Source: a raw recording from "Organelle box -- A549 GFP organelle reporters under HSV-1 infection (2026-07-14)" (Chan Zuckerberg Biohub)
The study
Live A549 human lung adenocarcinoma cells, one GFP-tagged organelle marker per well, are left uninfected or given mCherry-tagged herpes simplex virus 1 (HSV-1) at MOI 3 and imaged on a spinning-disk confocal every 3 h.

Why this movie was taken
It is one of many fields in a survey of organelle reporters during infection, not chosen for any event. This field received virus; uninfected wells A3 and B3 are the controls. Top left: GFP, labelled ATG101 (autophagosome formation sites) by the archive. That name is doubtful: the pattern matches EDC4 (P-bodies) on other plates, so lines may have been swapped. Top right: label-free phase. Bottom left: viral mCherry, which fills infected cells. Bottom right: Hoechst (DNA). GFP is a maximum projection that may not span the whole cell depth; the other panels are single planes. There are 7 frames, at 0 to 18 h after virus addition, 0.351 µm per pixel. Fluorescence has gamma 0.7 and fixed contrast, and the brightest parts can saturate. Bleaching, drift and focus are uncorrected. Cells can move, divide or detach unseen between frames.

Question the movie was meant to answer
Do the GFP pattern, cell shape, nuclei and viral signal change over 18 h after virus is added, and if so when and in which cells?

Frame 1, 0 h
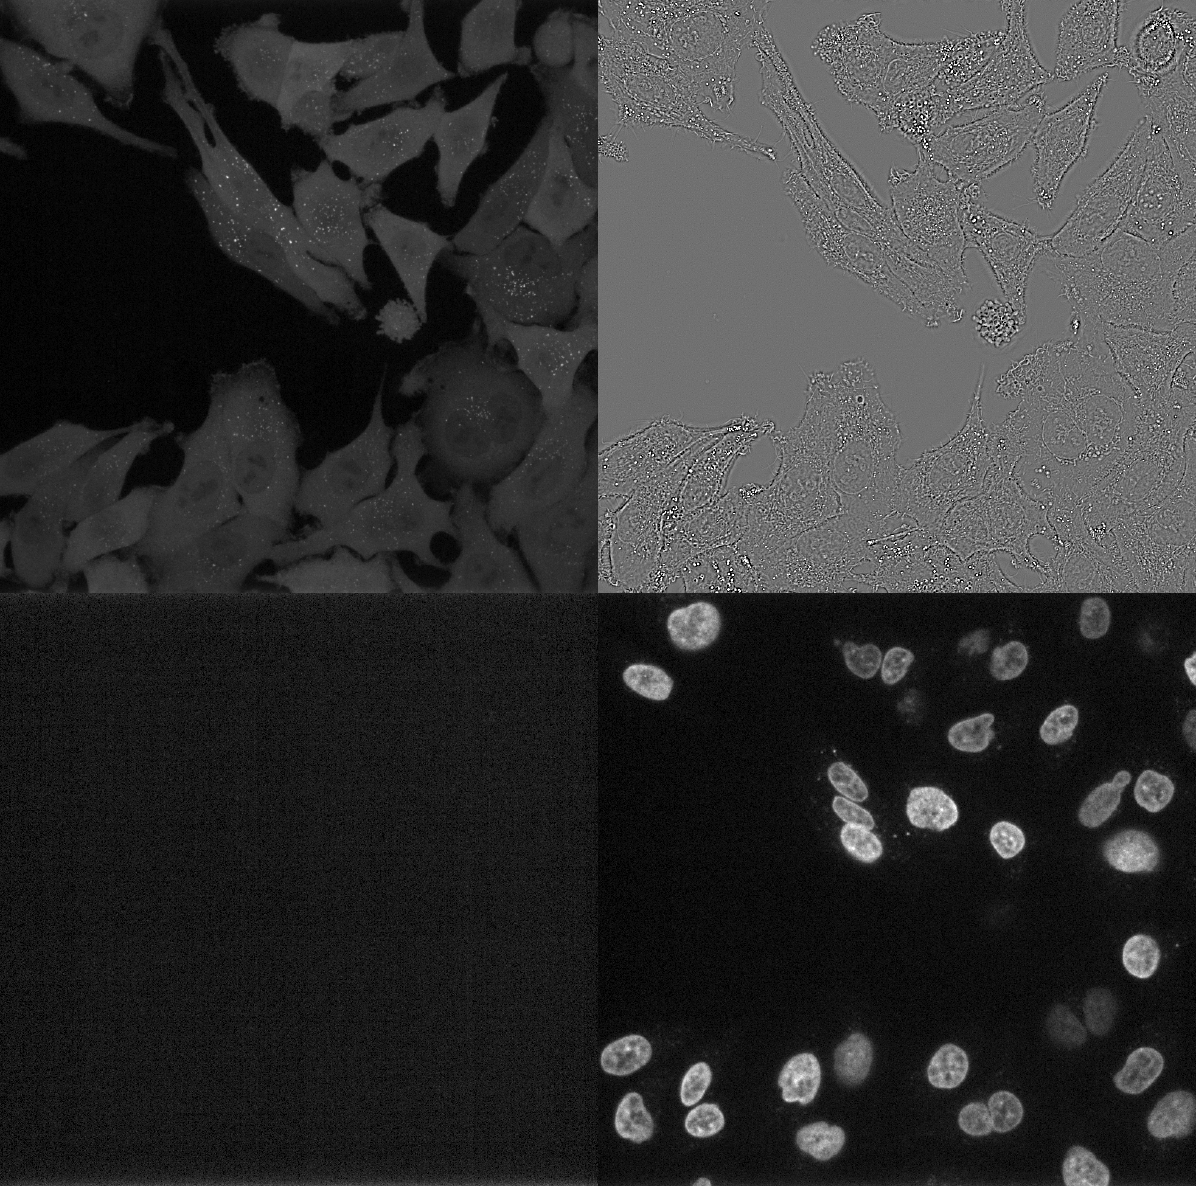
These A549 cells are still carrying out their own programme, with no viral gene expression detectable: the mCherry panel holds only noise, as expected just after virus addition. In other work, HSV-1 fuses with the cell, its capsid travels to a nuclear pore, and viral DNA is transcribed and replicated in the nucleus while host mRNA is degraded. mCherry therefore reports viral protein production rather than entry, and a dark cell may already contain virus.

The cells form a subconfluent epithelial sheet around open ground, mostly spread or spindle-shaped with thin protrusions, so their adhesions and cytoskeleton appear intact. Their oval nuclei keep textured chromatin and dark nucleolar gaps, the host layout that viral replication compartments could displace. One small, knobbly, rounded cell is probably dying or detaching; at this time it cannot be credited to infection.

The GFP protein is mostly diffuse, with small puncta that are plentiful in a few cells, including an elongated one beside the gap, and sparse in others. If it is ATG101, the puncta would be autophagosome initiation sites; if EDC4, they would be P-bodies, where mRNA is decapped and stored. This baseline variation means later changes must be judged cell by cell and against the uninfected wells.

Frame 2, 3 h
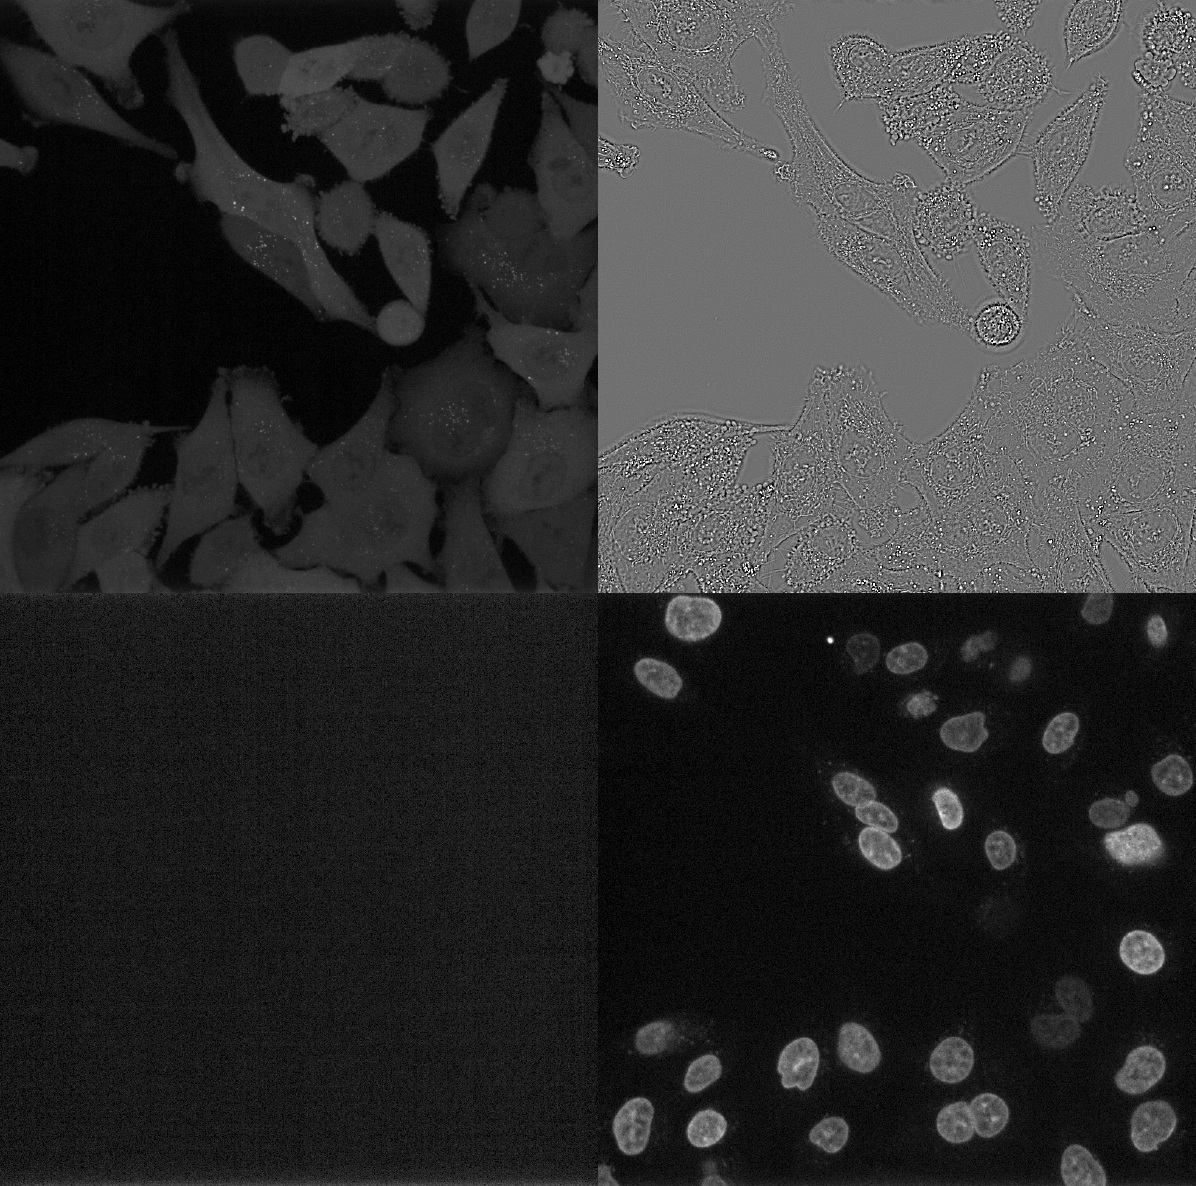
The cells are being remodelled before the virus makes detectable protein: mCherry is still only noise at 3 h. In other work, HSV-1 immediate-early genes are already active by this time, so infection may be under way, but nothing here shows which cells carry virus.

Several cells in the group above the gap have drawn in and rounded. The one beside the elongated cells has gone from spread to compact, and its nucleus has shrunk in section from about 260 to 150 µm², as if loss of adhesion and contraction had squeezed or lifted it. Cells below the gap remain spread, and the sheet covers almost the same ground as before (61 to 59%). The uninfected fields gain ground over the same interval, so the sheet here has stopped expanding, which early infection could cause, although one such cell could equally reflect motility or stress.

GFP puncta have thinned in the elongated cells but persist in two large, flat cells. Puncta also thin by 3 h in some uninfected fields, so this loss need not be viral; settling after handling, bleaching or focus could explain it. Most nuclei remain oval, without clear replication compartments.

The knobbly cell is now a smooth, attached sphere, so its fate is still open.

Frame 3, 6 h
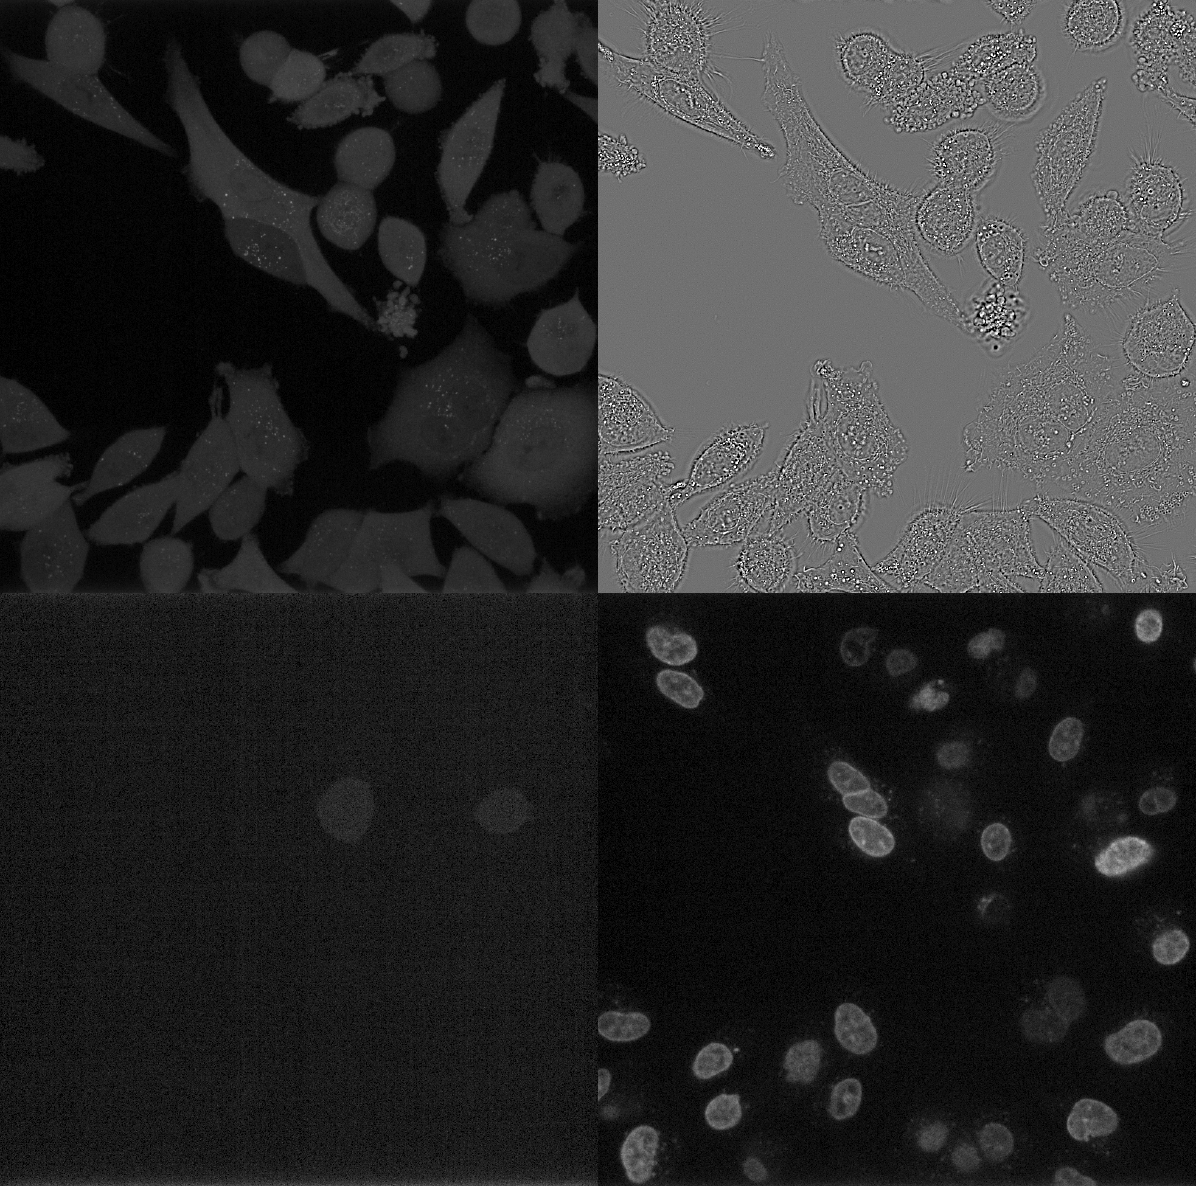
Viral protein production becomes detectable now. Two cells fill faintly with mCherry: the compact cell beside the elongated pair and a small rounded cell against the flat, punctate one. Entry was probably near-simultaneous, so the others may be uninfected or expressing more slowly. Both mCherry-positive cells are round and their Hoechst signal has become dim and blurred, perhaps because rounding lifted the nucleus out of the single plane, although viral disruption of chromatin could contribute.

Retraction extends well beyond them and now separates this well from the controls. Cells across the field have pulled in, opening gaps below the clearing and leaving thin retraction fibres where adhesions held, and the sheet's cover has fallen from 59 to 44%. Over the same 3 h, cells in uninfected wells kept spreading, to 66–84% cover. The contraction therefore goes with exposure to virus and runs ahead of detectable mCherry, perhaps through early viral proteins or host shutoff, though nothing here identifies the mechanism.

The mCherry-negative sphere has broken into blebs, consistent with apoptosis.

GFP puncta persist in the elongated and flat cells, and the first mCherry-positive cell also has some, so there is no general disassembly.

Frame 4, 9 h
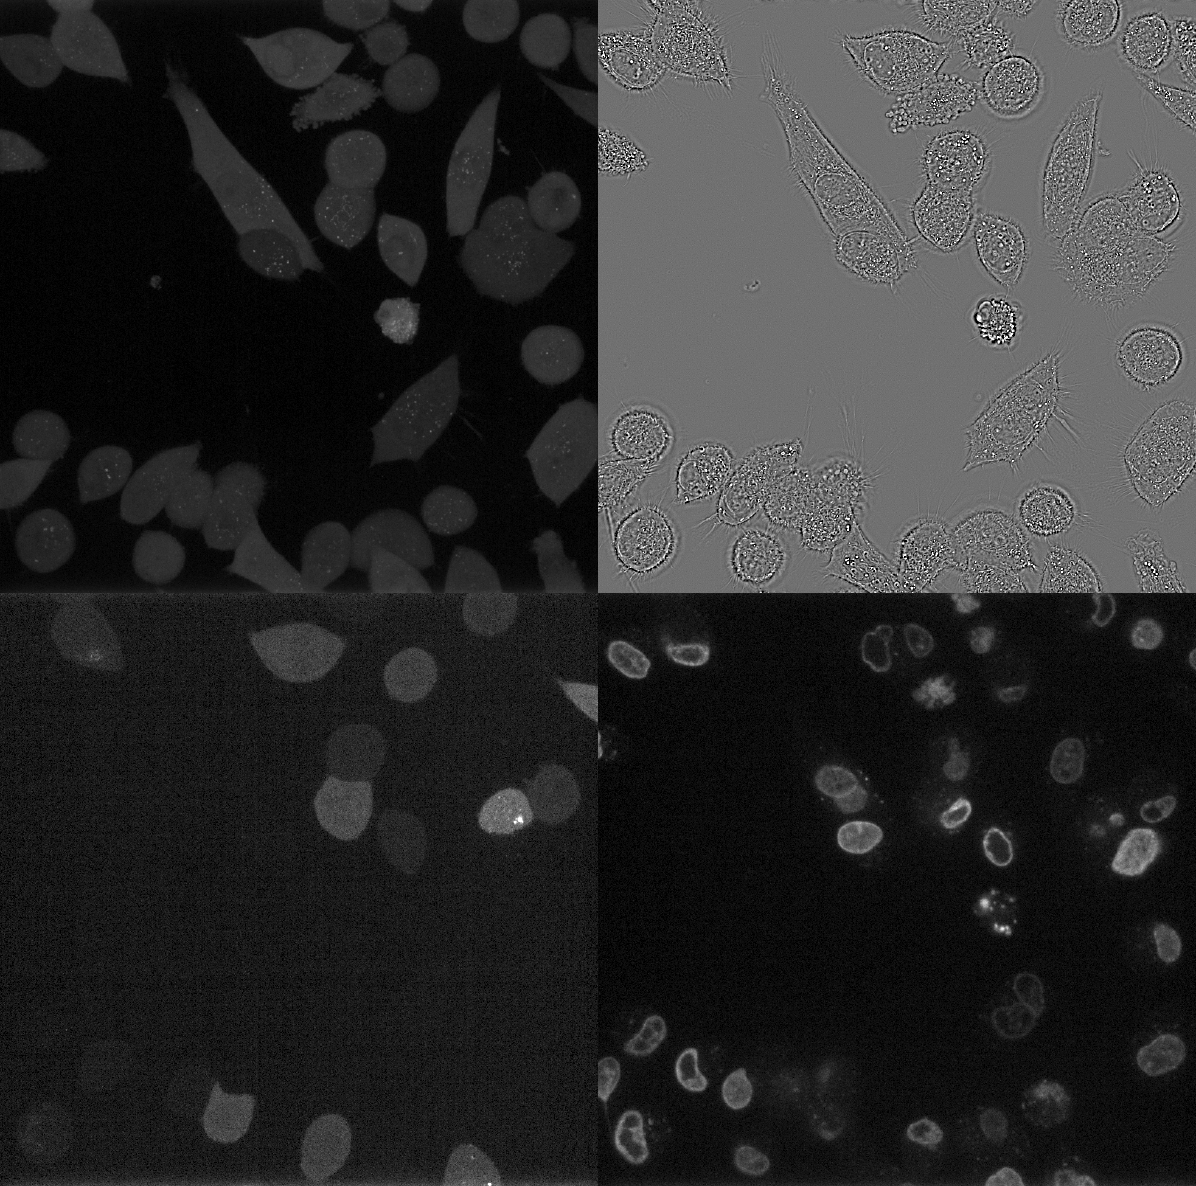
Viral gene expression now spreads through the population: about fifteen cells carry mCherry, against two at 6 h. The earlier pair has brightened, and the one against the flat, punctate cell is brightest, with small intense spots that may be aggregates or vesicles. So soon after the first pair, the others probably express more slowly from the original inoculum rather than from secondary spread.

Nuclei in several mCherry-positive cells have become hollow, their DNA confined to a rim, including the teardrop-shaped cell above the clearing and the faint cell beside the dying one. In other work, growing replication compartments push host chromatin outward, which fits. The large binucleate cell below the clearing shows similar rims without mCherry, perhaps earlier in infection; it has also shrunk, leaving retraction fibres.

The elongated pair remains mCherry-negative with filled nuclei, yet has retracted. GFP puncta persist in both mCherry-positive and mCherry-negative cells. The dying cell now contains bright DNA fragments, strengthening apoptosis.

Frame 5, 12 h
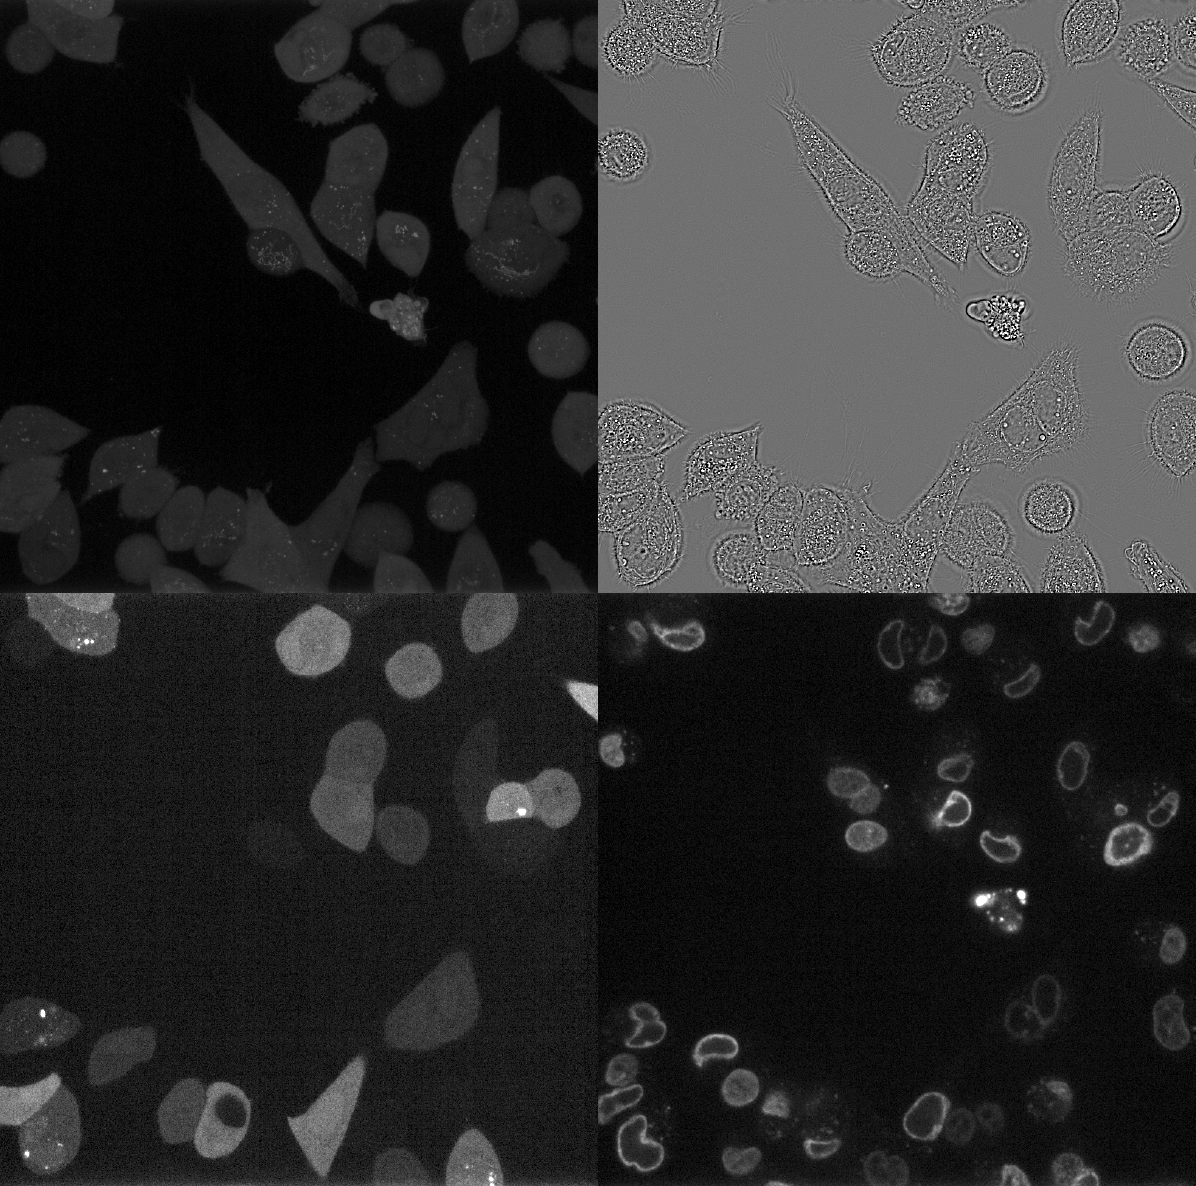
Infection deepens in cells already expressing and emerges in new ones: mCherry has brightened in most positive cells and now fills about twenty-five. The binucleate cell below the clearing had rimmed nuclei at 9 h and makes clear mCherry only now. The flat, punctate cell and its spindle-shaped neighbour instead gain faint mCherry and move their DNA to the nuclear edge within this same interval, while the long cell's round partner turns on faintly with its nucleus still filled. The order of the two signs therefore varies from cell to cell. About half the measurable nuclei are now hollow, some bent into crescents, probably by replication compartments. The long cell remains negative with filled nuclei.

The GFP structures change form. In the teardrop-derived cell, the long cell's partner and the flat cell, round puncta are joined by winding threads, which make a mesh in the partner and run along the nucleus in the flat cell. Similar threads occur at 12 h in other virus-treated fields, whereas the uninfected fields examined show round puncta. The threads may be tubulated membrane or particles strung along microtubules; fast particles smeared through the projected stack are also possible.

The binucleate cell and the touching mCherry-positive pair have spread again, so single infected cells can still rebuild adhesion although the sheet as a whole stays contracted. Intense mCherry spots appear in more cells, probably as aggregates or in vesicles. The apoptotic cell blebs further, still without mCherry.

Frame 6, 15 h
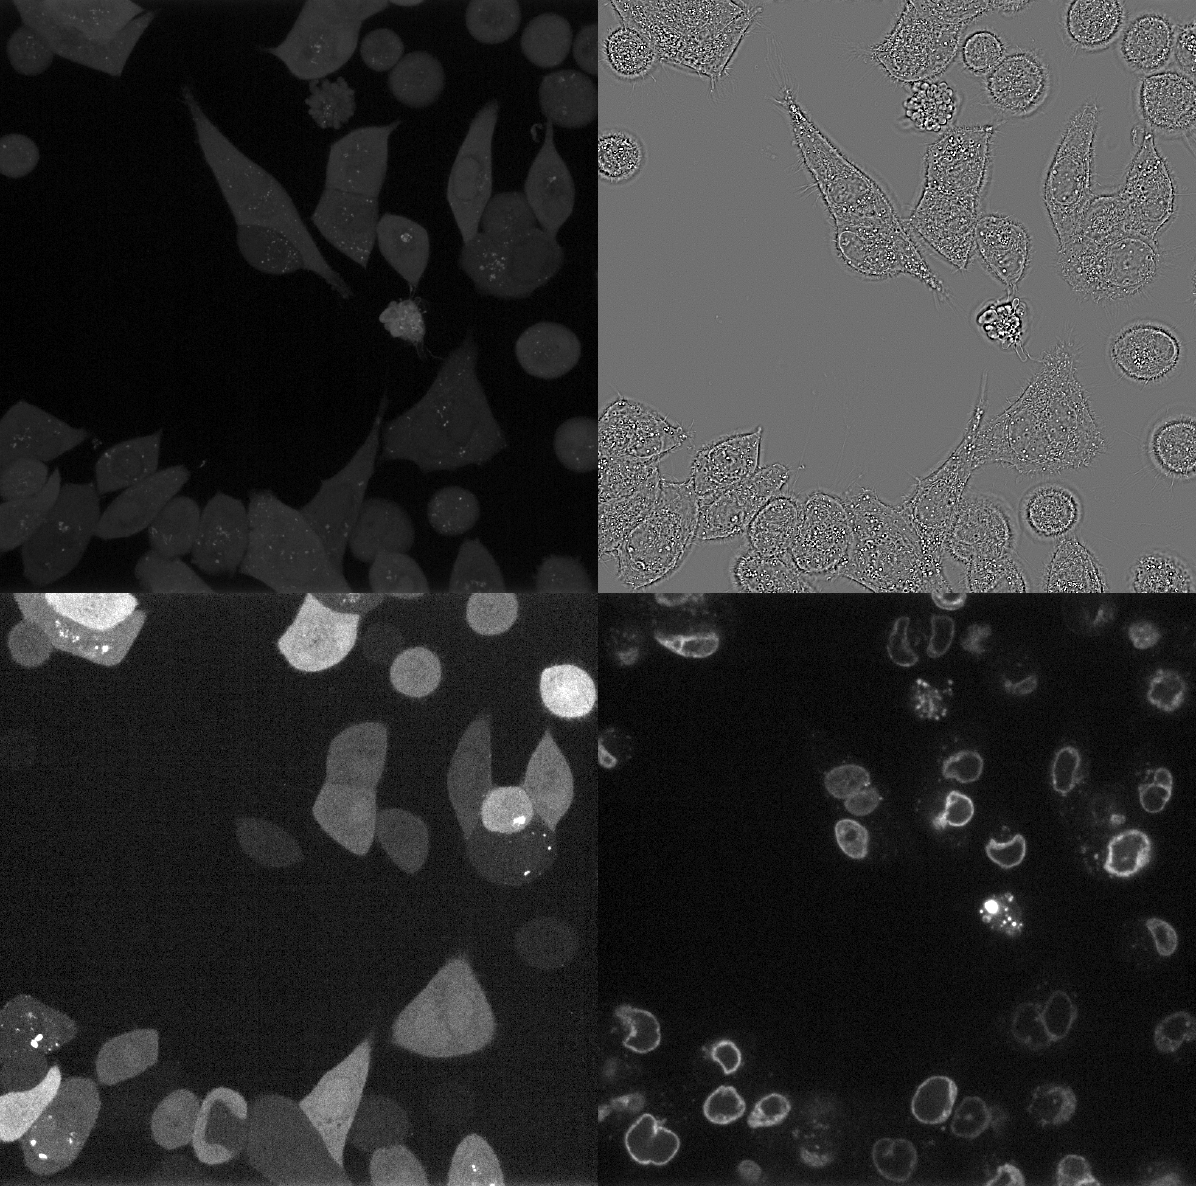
Infection is still recruiting cells: about ten more have become detectably mCherry-positive since 12 h, and late-expressing cells brighten strongly, among them the binucleate cell, the spindle-shaped neighbour and the long cell's partner. The flat cell has gained intense mCherry spots. The isolated round cell above and beside the binucleate one had a filled nucleus at 12 h; its chromatin is now hollowed to one side as faint mCherry appears, so both signs arise within the same 3 h. The round cell at the field's left edge does the same, with mCherry barely above background. A round cell at the right edge, below the isolated one, has a hollowed nucleus but no detectable mCherry, so nuclear change can still come first. In other work chromatin margination accompanies growth of the replication compartment (PMC6832731), which the reporter does not measure directly. The long cell stays negative with filled nuclei, so it may be uninfected or restricting expression.

Infected cells can still remodel adhesions: the long cell's partner and the round cell beside the bright spot-containing one have re-spread. The GFP threads seen at 12 h have gone from the partner and the flat cell, leaving scattered puncta in one and clumps beside the nucleus in the other, so the threads were transient there.

A second mCherry-negative cell, spiky with a lumpy nucleus since 3 h, has blebbed and its DNA has fragmented, consistent with apoptosis. Its early abnormality means stress before or apart from infection is as likely as infection stopped before detectable mCherry.

